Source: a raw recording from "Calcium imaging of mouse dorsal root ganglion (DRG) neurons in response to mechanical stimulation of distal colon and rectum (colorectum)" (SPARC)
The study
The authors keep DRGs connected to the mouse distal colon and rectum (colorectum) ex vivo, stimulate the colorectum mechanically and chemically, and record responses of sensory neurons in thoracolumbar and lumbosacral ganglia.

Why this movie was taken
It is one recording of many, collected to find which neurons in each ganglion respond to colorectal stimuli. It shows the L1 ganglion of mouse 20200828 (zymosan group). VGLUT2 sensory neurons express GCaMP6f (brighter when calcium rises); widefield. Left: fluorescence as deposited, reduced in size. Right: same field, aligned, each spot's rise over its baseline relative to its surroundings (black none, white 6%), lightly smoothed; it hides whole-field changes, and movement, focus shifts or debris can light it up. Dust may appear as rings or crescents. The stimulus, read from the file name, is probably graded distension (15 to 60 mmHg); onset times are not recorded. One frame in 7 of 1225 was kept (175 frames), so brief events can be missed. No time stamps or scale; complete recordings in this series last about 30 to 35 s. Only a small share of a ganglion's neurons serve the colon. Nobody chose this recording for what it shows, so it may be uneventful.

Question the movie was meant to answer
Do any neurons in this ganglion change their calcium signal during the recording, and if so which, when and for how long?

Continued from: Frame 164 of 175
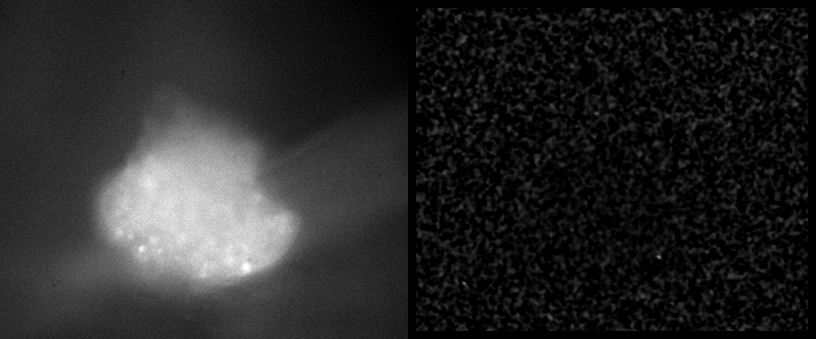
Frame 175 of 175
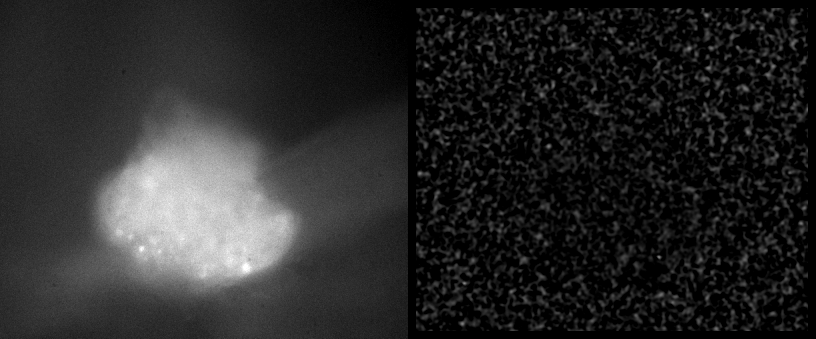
Both responding neurons remain at their calcium baseline to the end of the recording, about 2 s more, which brings the first neuron's silence to roughly 7 to 8 s if the recording has the usual length, its longest. The ganglion stays at rest too. The speckle strengthens at frame 175 both inside and outside the ganglion, so it is noise rather than shared neuronal activity; a faint haze at the margin in that frame is not a response.

Overall, two neurons responded. One at the margin, beside the very bright cell, was active at about frames 11 to 39, 77 to 88 and 109 to 127, with a weak late burst at 129 to 133. Another, about two soma widths deeper, was active once, at about frames 50 to 72. The ganglion was displaced four times, at about frames 9 to 34, 42 to 66, 75 to 98 and 107 to 131, each farther than the last. Such slides fit rising steps of distension tugging on the nerve. The marginal cell fired promptly at the first, third and fourth and the deeper cell late in the second, which favours evoked responses. Without a pressure trace, their identity as colonic afferents remains unproven.

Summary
Sensory neurons in the L1 ganglion report events in their target tissue as spikes. When spikes invade the soma, calcium channels open and GCaMP6f brightens; when firing slows, pumps, exchangers and buffers clear the calcium and the signal falls. Here two neurons went through this cycle at different times. A dim cell at the margin, beside a very bright one that stayed quiet, was active at about frames 11 to 39 (about 5 s if the recording lasts 30 to 35 s, peak about 13% above its surroundings), 77 to 88 (about 2 s) and 109 to 127 (3 to 4 s, jumping sharply at 118), with a weak late burst at 129 to 133. A second cell, about two soma widths deeper, was active once, at about frames 50 to 72 (4 to 4.5 s, peak about 6%). The whole ganglion also slid and returned four times, at about frames 9 to 34, 42 to 66, 75 to 98 and 107 to 131, each time farther, from about a tenth to a third of a soma's width. These slides are probably the mechanical trace of four rising distension steps. An earlier study with a similar preparation used 15, 30, 45 and 60 mmHg for 5 s each (PMC6513768), and each slide lasts about that long.

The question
Yes: two neurons changed their calcium signal, at the times above. The movie answers which, when and for how long clearly for these cells, but only partly for the ganglion, because deep, blurred or briefly active neurons could be missed. Frames 20 and 118 show the marginal soma raised and frame 60 shows the deeper one raised in a different place; at frames 1, 48, 105 and 175 both are at baseline. Displacement does not create the pulses: they survive compensation for it, vary while it is steady, and the bright neighbour stays level. The pinpoint specks are fixed dust that the tissue slides under. Whether distension caused the responses is likely but not proven, because no pressure trace is available.

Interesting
First, the marginal neuron started within about half a second of the first, third and fourth slides, which favours an evoked response over spontaneous firing. Direct traction on the ganglion could also fire it. Recording pressure with the images, and tugging the ganglion gently without distending the gut, would separate these. Another recording of this ganglion shows similar slides with a different neuron active.

Second, neither cell encodes pressure simply. The marginal cell skipped the second slide, and the deeper cell answered only that one, about 1.5 s late. Low-threshold muscular afferents were defined elsewhere by responding to all four pressures and high-threshold ones by responding from 30 mmHg up (PMC6513768); neither cell fits. They may sense local deformation, fluid movement or changing tension, be sensitized, or simply be irregular. Repeating the steps in shuffled order would test this. Colonic contractions are a weaker explanation if nifedipine was in the bath, as in that study, but the bath here is not recorded.

Third, firing often declined while the slide was held: the marginal cell stopped about 2 s before the third release, and the deeper cell dimmed from about frame 61. This fits adaptation of the endings. However, the marginal cell reloaded at frame 33 and surged at 118 during steady holds, so adaptation is not the whole story. I am moderately sure; full-rate imaging with axon recording would test it.

